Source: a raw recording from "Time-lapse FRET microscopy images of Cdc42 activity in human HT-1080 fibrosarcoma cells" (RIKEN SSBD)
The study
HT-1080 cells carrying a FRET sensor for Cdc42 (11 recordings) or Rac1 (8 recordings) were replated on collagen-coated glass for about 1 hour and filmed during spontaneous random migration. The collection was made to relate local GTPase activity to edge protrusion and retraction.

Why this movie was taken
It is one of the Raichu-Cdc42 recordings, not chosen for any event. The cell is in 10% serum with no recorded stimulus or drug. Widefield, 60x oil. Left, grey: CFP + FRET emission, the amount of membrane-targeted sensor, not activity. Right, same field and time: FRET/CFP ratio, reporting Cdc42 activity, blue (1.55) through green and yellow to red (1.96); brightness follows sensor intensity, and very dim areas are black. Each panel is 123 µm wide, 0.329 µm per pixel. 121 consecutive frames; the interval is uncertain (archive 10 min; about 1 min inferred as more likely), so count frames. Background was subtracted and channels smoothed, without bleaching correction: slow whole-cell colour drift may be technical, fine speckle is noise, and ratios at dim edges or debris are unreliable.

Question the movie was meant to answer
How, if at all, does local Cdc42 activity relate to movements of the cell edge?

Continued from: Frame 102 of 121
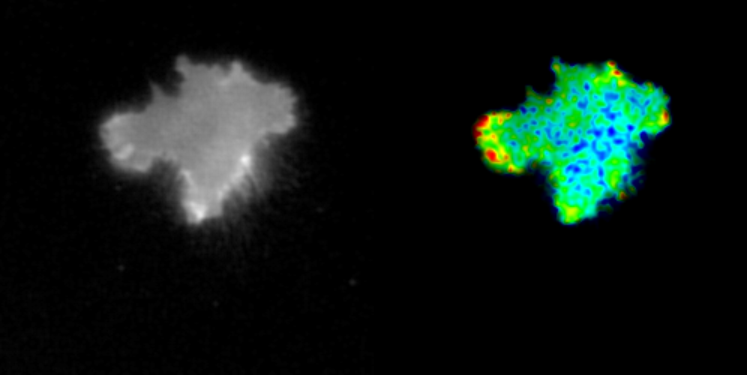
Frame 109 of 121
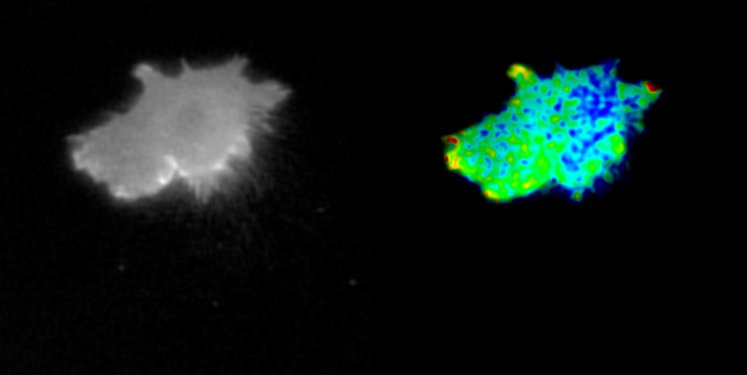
The cell concentrates on the corner front that was strongest at frame 102 and drops most rivals. The tapered tail cools at frame 103 while nearly in place, then shortens by about 5 µm at frame 104, leaving fibres and a dense ridge. The hot corner on the former shoulder ground also goes quiet at frame 103, turns jagged and draws in roughly 4–5 µm by frame 105. Both fit inactivation first, then contraction.

In the main front, Cdc42 activity leaves its upper side and concentrates along the margin facing the old tail by frame 105. That margin advances some 8–11 µm by frame 109 and the tip about 10 µm, consistent with GEF input redirecting actin assembly. Its band then breaks into patches while the tip stays hot.

Rivals still arise: an already warm upper corner puts out a dense, active lobe by frame 105, which quiets by frame 108 and starts to slip back. New active-tipped processes extend nearby, though their thin tips make the ratios less certain.

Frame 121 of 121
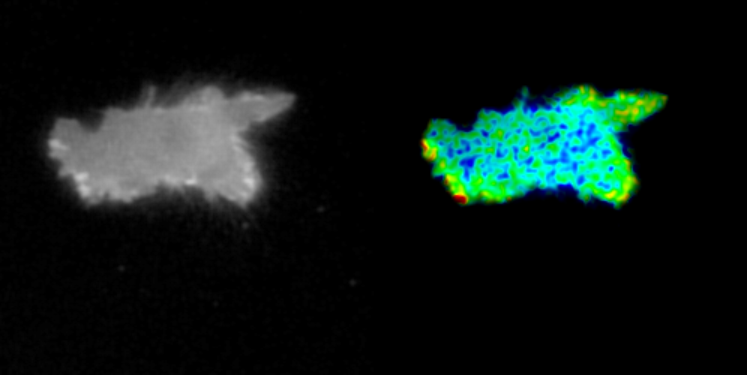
The cell revives its paused main front while building a rival at the opposite end, so it stretches again. Cdc42 activity in the main front shrinks to a small tip spot by frames 113–115, yet the edge slips only about 2 µm. The rim reactivates at frame 116 as the edge restarts, and it advances about 9 µm by frame 121, so inactivation does not ensure collapse; surviving adhesions may have held it.

The upper margin runs through a whole cycle: it pushes out an active apex by about 5 µm at frames 112–113, stops while still active at frame 114, is quiet at frame 115 while nearly extended, and withdraws about 10 µm by frame 119, leaving fibres, probably through contraction. At the opposite end, a warm margin at frame 117 becomes an intensely active lobe and then a tapering process, about 14 µm in all. The old tail corner also reactivates and fills out.

Across this recording, Cdc42 activity at the edge follows protrusion speed closely and on average peaks about one frame after it. Activity is usually low before the fastest withdrawal, with variable lag. Without perturbation, causality remains unproven.

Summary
This HT-1080 cell keeps remaking its polarity without a recorded cue. Local GEF input probably loads Cdc42 with GTP at part of the edge and helps actin assembly there. Each front then stalls, loses active Cdc42 and withdraws, probably by contraction, leaving retraction fibres. Frames 1–6 show one flank collapsing as a new front starts. Rival fronts coexist at frame 17, give way to one by frame 26, then reverse toward the former tail by frame 36. That front collapses at frames 39–41, and the cell stretches between two protrusions. The spiky tail corner becomes a strong front at frames 48–50. Control then passes among the flanks and apex (frames 55–77), a broad-end lobe (82–88), its neighbouring shoulder (to 92) and the opposite corner (98–109). At frame 121 the cell is again stretched between active ends. Individual fronts advance roughly 5–15 µm, but the cell body ends only about 11 µm from where it began: frequent polarity switches produce little lasting travel.

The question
The movie answers well on association and timing, not on cause. Local Cdc42 activity follows edge velocity closely: the correlation is about 0.65 in the same frame and rises to about 0.77 when activity is read one frame later. The most active 5% of edge sites nearly all advance, and 70% of the least active fifth retract. So activity on average slightly trails motion rather than leading it; three other cells of the set give lags between about 0.3 and 1.5 frames. Work on breast cancer cells also finds Cdc42 activity peaking after edge velocity (PMC10297213), so a lag does not exclude a driving role, for example if speed depends on how fast Cdc42 is being activated. At starts, activity usually rises with movement (frames 14–15, 27, 55, 116), though a few sites light up first (2–3, 63, 66). At ends, the advance stops while Cdc42 is still active (frames 10–11, 36–37, 68–69, 88), activity then fades, and it is low before the fastest withdrawal (14–17, 39–41, 45–47, 71–76). Exceptions are few: active patches fade without making protrusions (frames 49 and 85), active margins can barely move (frame 6), and quiet edges can withdraw slowly (47) or reactivate (113–121). One unperturbed cell with an uncertain frame interval cannot show causation.

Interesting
1. Active zones and protrusions move sideways along the edge together. One passes about halfway round the cell between frames 31 and 41, faintly at frames 39–40 and at roughly 7–8 µm per frame; activity returns the other way by frame 52, then spreads both ways to frame 58. This could be a travelling excitable GTPase–actin wave, or successive activation of neighbouring sites. In the three other cells checked, active zones stay in place longer. Confidence: high for the shift, low for the mechanism. Test: faster imaging, plus local optogenetic GEF recruitment to see whether activity spreads.

2. Edges stop first, quieten next and let go last. The quiet pause varies: about one frame before collapse at frames 53–54, about three at 71–74, or until rescue at 116. Tension or Rac1 may end the advance, while adhesion strength and RhoA-driven contraction may set the pause. Confidence: moderate for the order, low for the cause. Test: image paxillin and a RhoA or Rac1 sensor alongside Cdc42, and inhibit ROCK; pauses should lengthen if contraction sets them.

3. New fronts repeatedly re-cover fibre-strewn ground (frames 41, 47, 77 and 92). Fibres or deposited matrix could act as a spatial memory that keeps the cell local, although a cell that stays put would revisit it by chance. Confidence: low. Test: compare re-entry with randomised front positions, then laser-cut fibres or disrupt integrin adhesion.

